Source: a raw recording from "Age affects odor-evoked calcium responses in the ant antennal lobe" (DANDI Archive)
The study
The authors image odour-evoked calcium signals in the antennal lobe of living clonal raider ants (Ooceraea biroi), to ask whether odour coding differs between young, nurse-like ants (about two weeks old) and older, forager-like ants (about two months old).

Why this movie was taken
It is one of many recordings with general odorants, alarm pheromones or solvent; nobody chose it for what it shows. A 60-day-old worker (clonal line B; ie1-DsRed, ObirOrco-QF2, 15xQUAS-GCaMP6s) is given 48% 4-methyl-3-heptanol, an alarm pheromone, triggered from 2.4 to 7.4 s. Two-photon GCaMP6s reports calcium in Orco-positive olfactory sensory axons in the glomeruli. Right lobe; up is lateral, right anterior (picture may be rotated or mirrored). Top row: mean of 4 planes 25-70 µm deep; bottom row: 85-130 µm. Left: fluorescence. Right: dF/F against the first 3 volumes (dark grey none, brighter a rise, black a fall). 40 volumes, 1.21 s apart, 0-47.18 s; 0.385 µm per pixel. Only 8 of 33 planes are used, so some glomeruli are missed. Planes are aligned in x and y only; depth shifts can cause flicker or lobe-wide bright and dark mottling, and bleaching slow dimming.

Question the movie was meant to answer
Does calcium in the antennal lobe of this older ant change around the odour pulse, and if so where, when and for how long?

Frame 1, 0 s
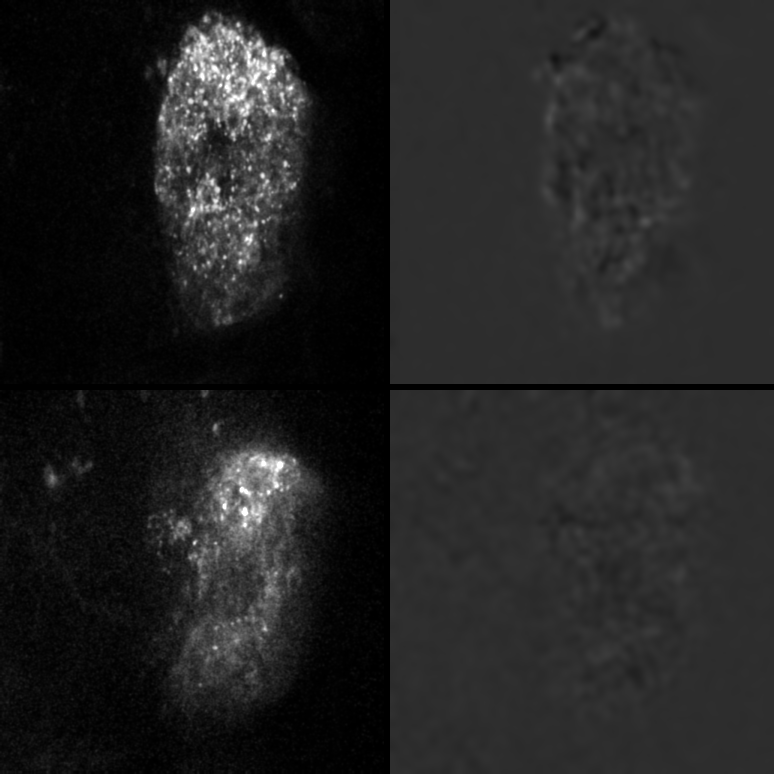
The antennal lobe is the ant's first olfactory relay. Olfactory sensory neurons in the antenna send axons here, and in insects generally those sharing a receptor converge on the same glomerulus, where they synapse onto projection neurons and local interneurons. In this line only Orco-positive sensory axons carry GCaMP6s, so the signal reports presynaptic calcium: when odour opens receptor-Orco channels in the antenna, spikes should invade the terminals, open voltage-gated calcium channels and brighten particular glomeruli. The test is whether 4-methyl-3-heptanol, an alarm pheromone, does this in a 60-day-old worker, and whether the calcium stays in a few glomeruli or spreads.

No odour has been triggered yet, so the axons are at rest. Their terminals pack the superficial lobe as dense bright puncta, strongest laterally; deeper, labelled axons are brightest in a lateral cluster and fainter around a dim core and in the medial part. This resting pattern probably reflects axon density and GCaMP level as well as resting calcium, so it does not map activity. The dF/F is nearly flat, with fine paired light and dark streaks along the superficial edge that fit slight tissue movement. Because this volume belongs to its own baseline, flatness is partly built in.

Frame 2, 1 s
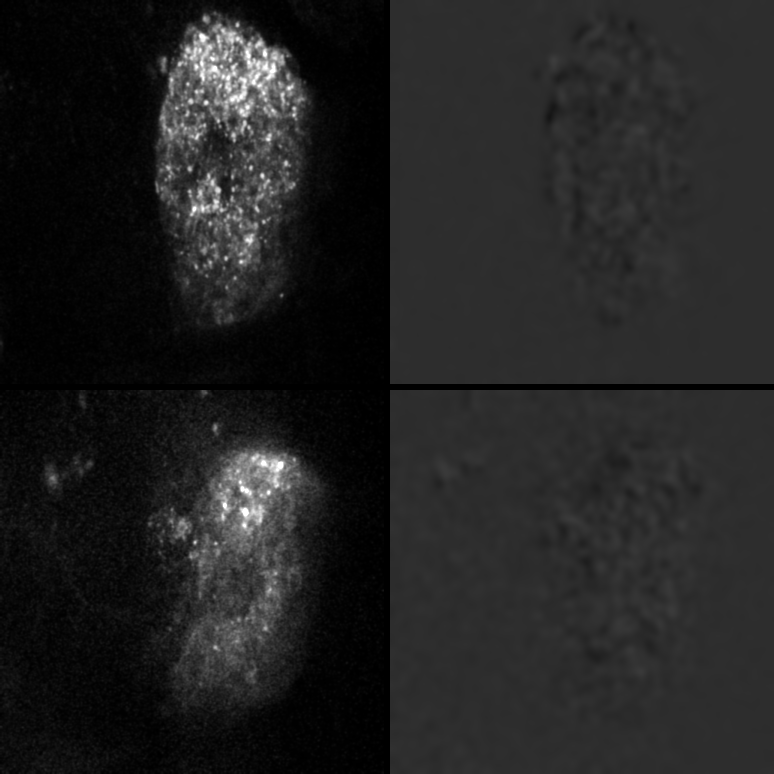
The sensory axons stay at rest: about 1 s before the odour trigger, no glomerulus at either depth gains or loses calcium as a unit. The same terminals carry the same puncta as before, and dF/F holds only fine mottling. The light and dark streaks along the superficial edge have partly swapped sign since the first volume, which fits the tissue shifting slightly and not terminals firing, since calcium entering an axon population should lift a whole glomerulus-sized patch.

Olfactory neurons in other insects often fire spontaneously without odour. If these do, their activity is too sparse or too steady to show here, because GCaMP6s sums spikes over a second or so and a constant rate would simply be part of the baseline. This volume is also one of the three that define that baseline, so the mottling gives only a minimum estimate of the noise a real response must exceed.

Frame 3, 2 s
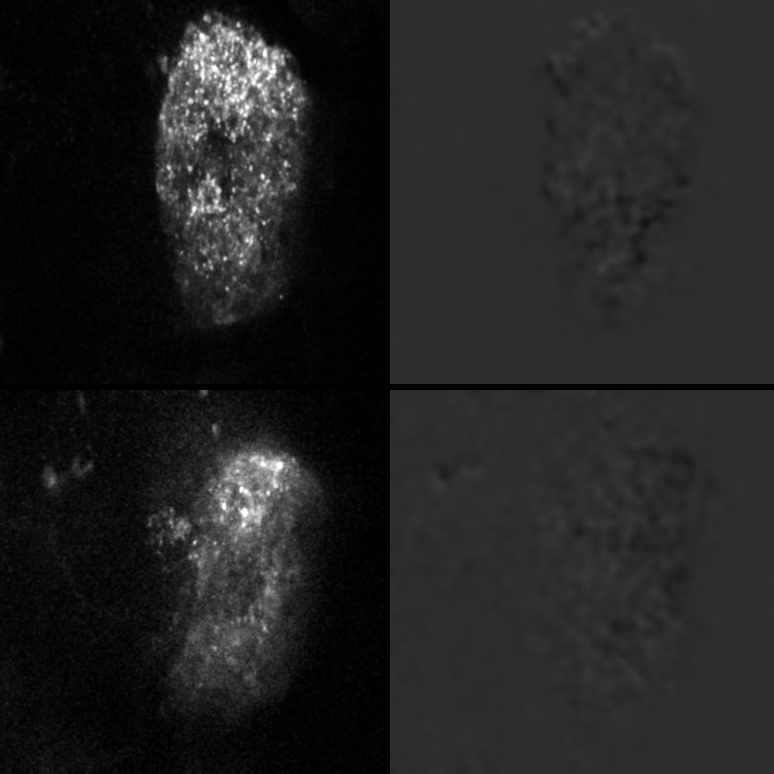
The sensory axons have still not responded, although the odour valve is triggered at about the moment this volume is taken. No glomerulus-sized patch gains calcium at either depth. The superficial medial half and the deep anterior margin show slightly stronger mottling, but it is fine-grained, with rises and falls side by side. Some deep puncta, including the small labelled structures outside the lobe, also change shape a little, so a slight depth shift is more likely than inhibition or firing.

Silence here is expected: the odour must travel to the antenna, cross the cuticle pores to reach the receptors and trigger spikes, and GCaMP6s then takes a few hundred milliseconds to brighten. This is the last baseline volume. If its acquisition ran past the trigger, any very early response would be partly averaged into the baseline, making later rises look slightly smaller, but none is visible.

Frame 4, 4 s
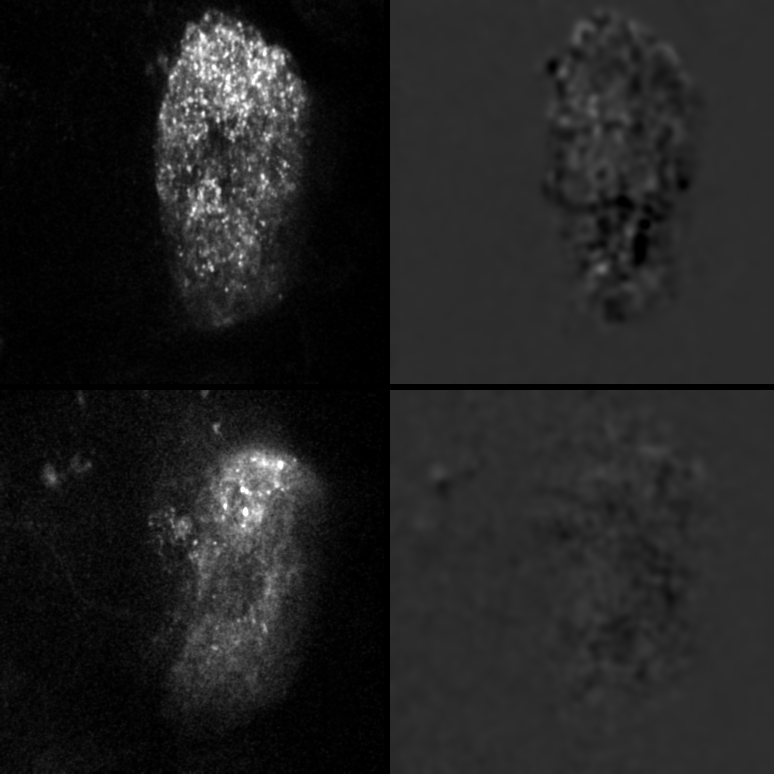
About 1.2 s after the valve trigger, the sensory axons still show no clear odour response. No glomerulus brightens as a compact unit at either depth, and the deep terminals stay near baseline. In the superficial lobe, dF/F now departs further from rest, with a faint, patchy rise in the lateral and central parts and sharp losses in the medial half, deepest toward its anterior side.

Tissue moving in depth explains this better than firing or inhibition: rises and falls lie side by side at the scale of single puncta, and a small labelled structure just outside the superficial lobe fades while others beside the deep lobe change shape. The movement might be the ant reacting to the pheromone or the air pulse, but it resembles the drift before the trigger, only stronger. The weak lateral-central rise could hide an early calcium signal; one that grows and holds a glomerular outline would support that. Odour delivery to the antenna may also simply lag the valve.

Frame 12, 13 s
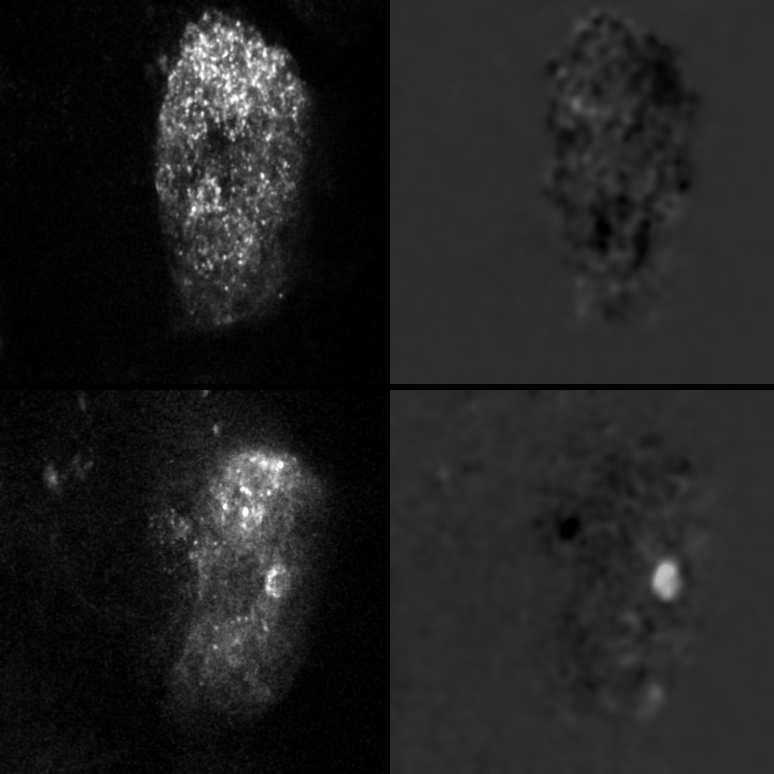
The sensory axons have now responded, in a restricted way. One deep glomerulus on the anterior side, about midway between lateral and medial, is strongly calcium-loaded: indistinct at 4 s, it now stands out in raw fluorescence as a bright rim around a dimmer core. That fits honeybee glomeruli, where sensory terminals crowd the outer layer. A second, weaker patch at the anterior-medial margin is up by about 20%. Both hold their places through a brief jolt of the tissue at 12 s, so movement is an unlikely cause.

The main rise began at about 5-6 s, during the pulse and roughly 3 s after the trigger. The valve closed nearly 6 s ago, yet this glomerulus is still climbing, from about 50% above baseline at 8 s to about 80% now. Slow indicator decay cannot produce a further rise, so lingering odorant or continued firing is probable.

In the superficial lobe, a spot only about 5 µm across on the lateral-posterior side has also gained 20-35% since 6 s and returns to the same place after the jolt. It may be a third, small response, though losses right beside it leave a depth shift possible. The broader superficial mottling at 4 s did not persist and was probably movement. Elsewhere the axons stay near baseline. The dark spot at the posterior edge of the deep lobe overlies puncta that come and go with depth, so it is probably not inhibition.

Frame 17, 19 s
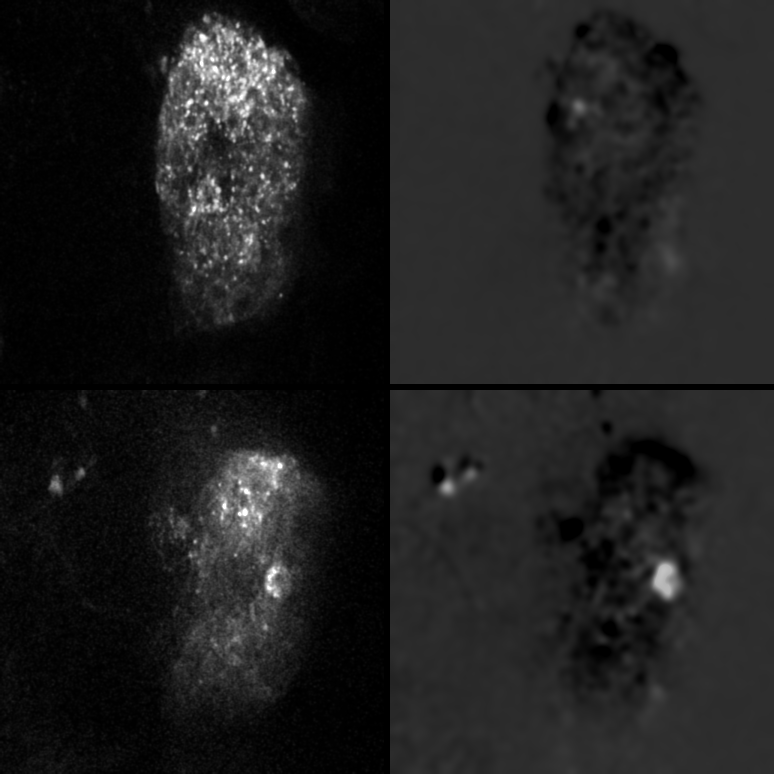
The responding sensory axons of the deep anterior glomerulus stay heavily calcium-loaded almost 12 s after the valve closed. The glomerulus went on brightening after 13 s and was about 100% above baseline at 15 and 18 s; its slight dimming at 19 s comes with a small misalignment. In fly sensory axons most calcium rises fall quickly once the odour stops [PMC5960692], and GCaMP6s usually decays within a few seconds, so a signal that still grows implies continuing calcium entry, because odorant lingers in the air or at the receptors, or because the neurons go on firing.

The weaker anterior-medial patch is still raised. At 18-19 s it stands about 10% above its surroundings, against 15-17% at 13-15 s, so its calcium has probably begun to fall, although a depth shift may exaggerate this. The small superficial lateral-posterior spot also returned to its earlier brightness as the lobe realigned, which favours a real response there. No neighbouring deep glomerulus has joined.

The brain moved strongly at 16-17 s, scattering rises and losses across the lobe. The main glomerulus stayed identifiable and recovered as the tissue settled, so its brief dimming was movement. The ant may be reacting to the alarm odour, but spontaneous movement is equally possible. The remaining dark lateral rim fits incomplete realignment in depth, not inhibition.

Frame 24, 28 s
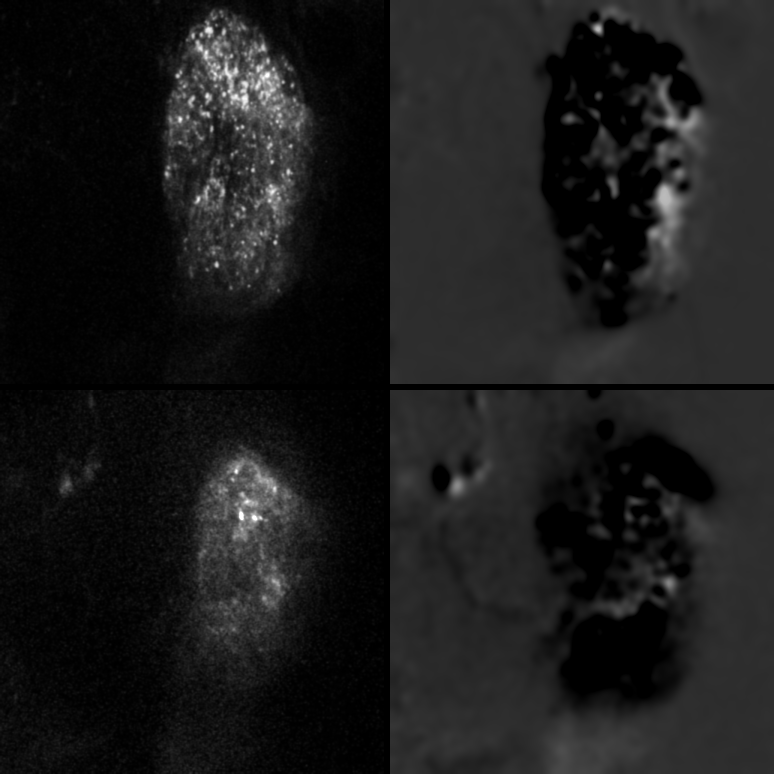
The responding sensory axons are probably still calcium-loaded, although this volume cannot show it directly. The brain has been moving between its resting position and a displaced one. Each time it came back near rest, the deep anterior glomerulus was brighter than before: about 120% above baseline at 23 s and 130% at 27 s, the highest yet, almost 20 s after the valve closed, with its bright rim intact. The lateral terminals dimmed slightly over the same period, so a general brightening does not explain it. At 28 s the tissue is displaced again and only a blurred remnant shows, which is too abrupt a loss for calcium clearance and the GCaMP6s decay that follows it. This continued climb strengthens the case for lingering odorant or sustained firing.

The weaker anterior-medial patch was also still raised, clearly at 23 s and more faintly at 27 s, so its calcium outlasts the pulse by nearly 20 s as well, while declining as the main glomerulus rises.

The broad losses across both depths, and the rise along the superficial anterior edge, appear when the lobe is displaced and largely vanish when it returns, so they are neither inhibition nor recruitment of new glomeruli. Muscle contraction around the head or gut probably drives this movement; whether the alarm odour provoked it cannot be told here.

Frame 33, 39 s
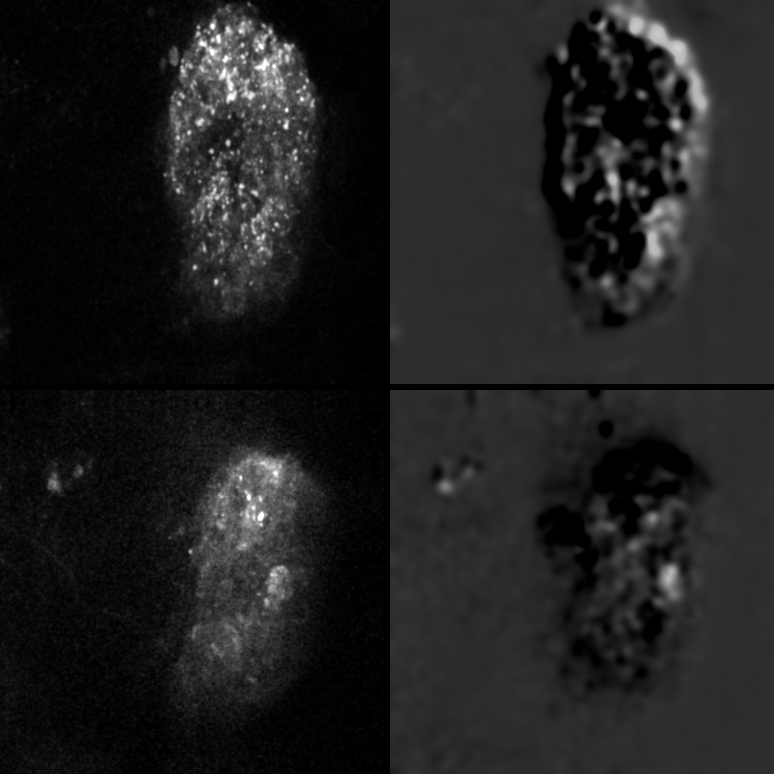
The sensory axons of the deep anterior glomerulus still hold raised calcium about 31 s after the valve closed, but the level is now probably falling. Even while the lobe was displaced at 34 s, its bright crescent was about as bright as the glomerulus had been at 13 s. The lobe has been steadier since 35 s, and the glomerulus is again a sharply bounded cluster of bright terminals with a compact dF/F rise, now filled and not rim-like, which suggests that another depth of it is being sampled. Within this steady stretch its fluorescence fell by about a tenth between 35-36 s and 38-39 s, while the lateral terminals barely dimmed. That fits a slow fall in calcium better than bleaching, although a small depth shift could contribute. Such persistence favours lingering odorant or continued firing over indicator decay, although it cannot tell the two apart.

The weaker anterior-medial patch has gone: nothing rises above its surroundings there at 35-39 s. No other deep glomerulus has clearly joined: a medial-posterior one shows a faint outline without gaining dF/F.

The lobe has not returned to its resting depth, since superficial losses and a bright anterior rim persist, so the size of the response is uncertain. A superficial anterior-medial patch now holds its place, but it arose with the displacement. It is more likely labelled tissue shifted into these planes than late recruitment.

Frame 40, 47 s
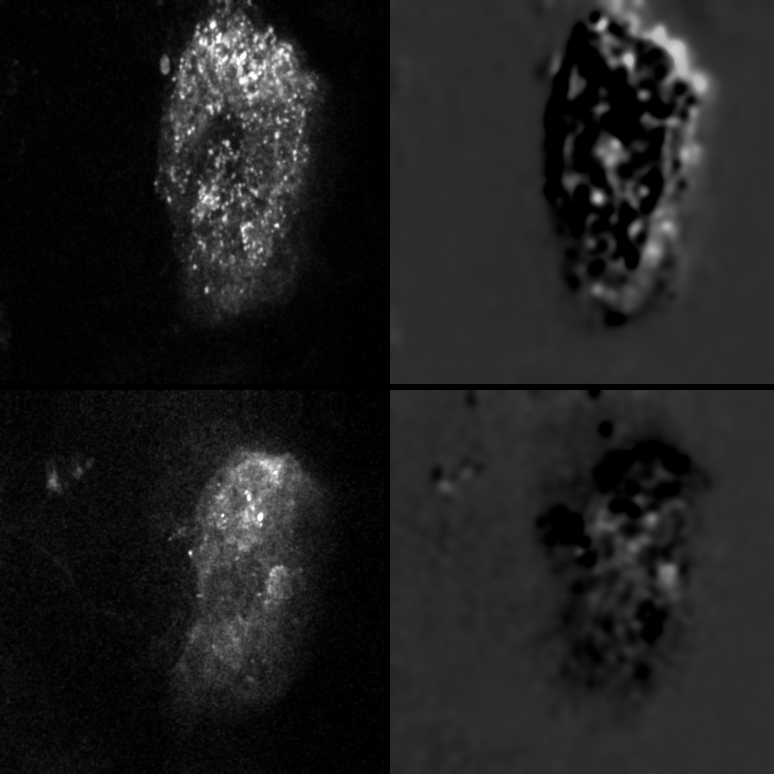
The sensory axons of the deep anterior glomerulus still hold some extra calcium as the recording ends, about 40 s after the valve closed, but probably less than at 39 s. The glomerulus kept a compact dF/F rise at 44-46 s, including at 45 s, when the superficial lobe moved nearer its resting position; now the rise is weaker and the terminals look smoother. Firing may be waning as odorant clears or receptors adapt, although bleaching or a depth shift could also dim them, so no end to the response can be dated.

The superficial anterior-medial patch and bright anterior rim largely vanished at 45 s and returned with the displacement, supporting movement over late recruitment. The medial-posterior outline has also faded without gaining dF/F.

In the sampled planes, then, the response is sparse: one deep glomerulus active long after the pulse, a weaker anterior-medial patch whose calcium was last seen raised at about 27 s, and possibly one small superficial spot whose end is hidden by the displacement. Without a solvent trial or a younger ant here, neither odour specificity nor an age effect can be judged.

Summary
Olfactory sensory neurons carry odour information from the antenna to glomeruli in the antennal lobe, and Orco-positive axon terminals report presynaptic calcium here through GCaMP6s. From 0 to about 4 s the terminals were at rest. One deep anterior glomerulus, midway between lateral and medial, began to rise at about 5-6 s, roughly 3 s after the valve trigger and before it closed. Its terminals formed a bright rim around a dimmer core by 13 s and went on brightening long after the valve closed, from about 80% above baseline at 13 s to about 130% at 27 s. It was still bright at 34 s, then weaker at 35-40 s and 43-47 s, partly because another depth was sampled. A weaker anterior-medial patch rose from about 7 s, was still raised at 23 s, faint at 27 s and gone by 35 s. A small superficial lateral-posterior spot rose from about 5-6 s and was still up at 19 s, a possible third response. Abrupt gaps in the main signal, near 16, 21, 24, 28, 31-33 and 41 s, coincided with brain displacement. Lingering odorant or continued firing explains the slow climb and persistence better than GCaMP6s decay alone.

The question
Yes, calcium changes after the odour trigger, so the movie answers partly: clearly for where and when it begins, poorly for when it ends. The frames at 0 and 2 s show rest, and the frame at 13 s shows one strong deep anterior glomerulus and a weaker anterior-medial patch. The main rise starts at about 5-6 s, peaks near 27 s in well-aligned volumes, and leaves a remnant at 47 s, about 40 s after valve closure. The second patch lasts until about 27 s. The superficial changes at 28 and 47 s are mainly displacement. In another 4-methyl-3-heptanol trial of this ant, a deep glomerulus in the same place rose slowly and outlasted the pulse, so the response is probably repeatable. The same ant's ethanol trial shows no further rise there, but that glomerulus was already bright at its start, so it is not a clean control. Unsampled glomeruli and the lack of a solvent or matched young-ant trial leave odour specificity and age effects unresolved.

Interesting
1. The main glomerulus goes on loading for almost 20 s after the valve closes, while the anterior-medial patch declines over the same time. Its receptor may be more sensitive to residual odorant, or its neurons may adapt less. The difference in time course is fairly certain, the cause is not. Measuring odorant at the antenna with a photoionization detector, across doses and pulse lengths, while recording from the axons would separate these.

2. Calcium is concentrated in the glomerular rim at 13 s and still looks crescent-shaped at 34 s, whereas from 35 s the signal looks more filled. Terminals may crowd the outer layer. The rim is clear, but the sudden later change is probably depth. Single-plane, high-resolution imaging with a calcium-independent axon label would test this.

3. The brain is displaced repeatedly, near 12, 16, 21, 24, 28, 31-34 and 41 s, after little movement before the pulse. This could be alarm-evoked motor activity, or spontaneous muscle or gut contraction. The recurrence is clear, but the link to odour is weak: the same ant also moved in its ethanol trial, and two other older ants given this pheromone showed no such jolts. Filming the ant's body across randomized pheromone, solvent and no-pulse trials would test it.

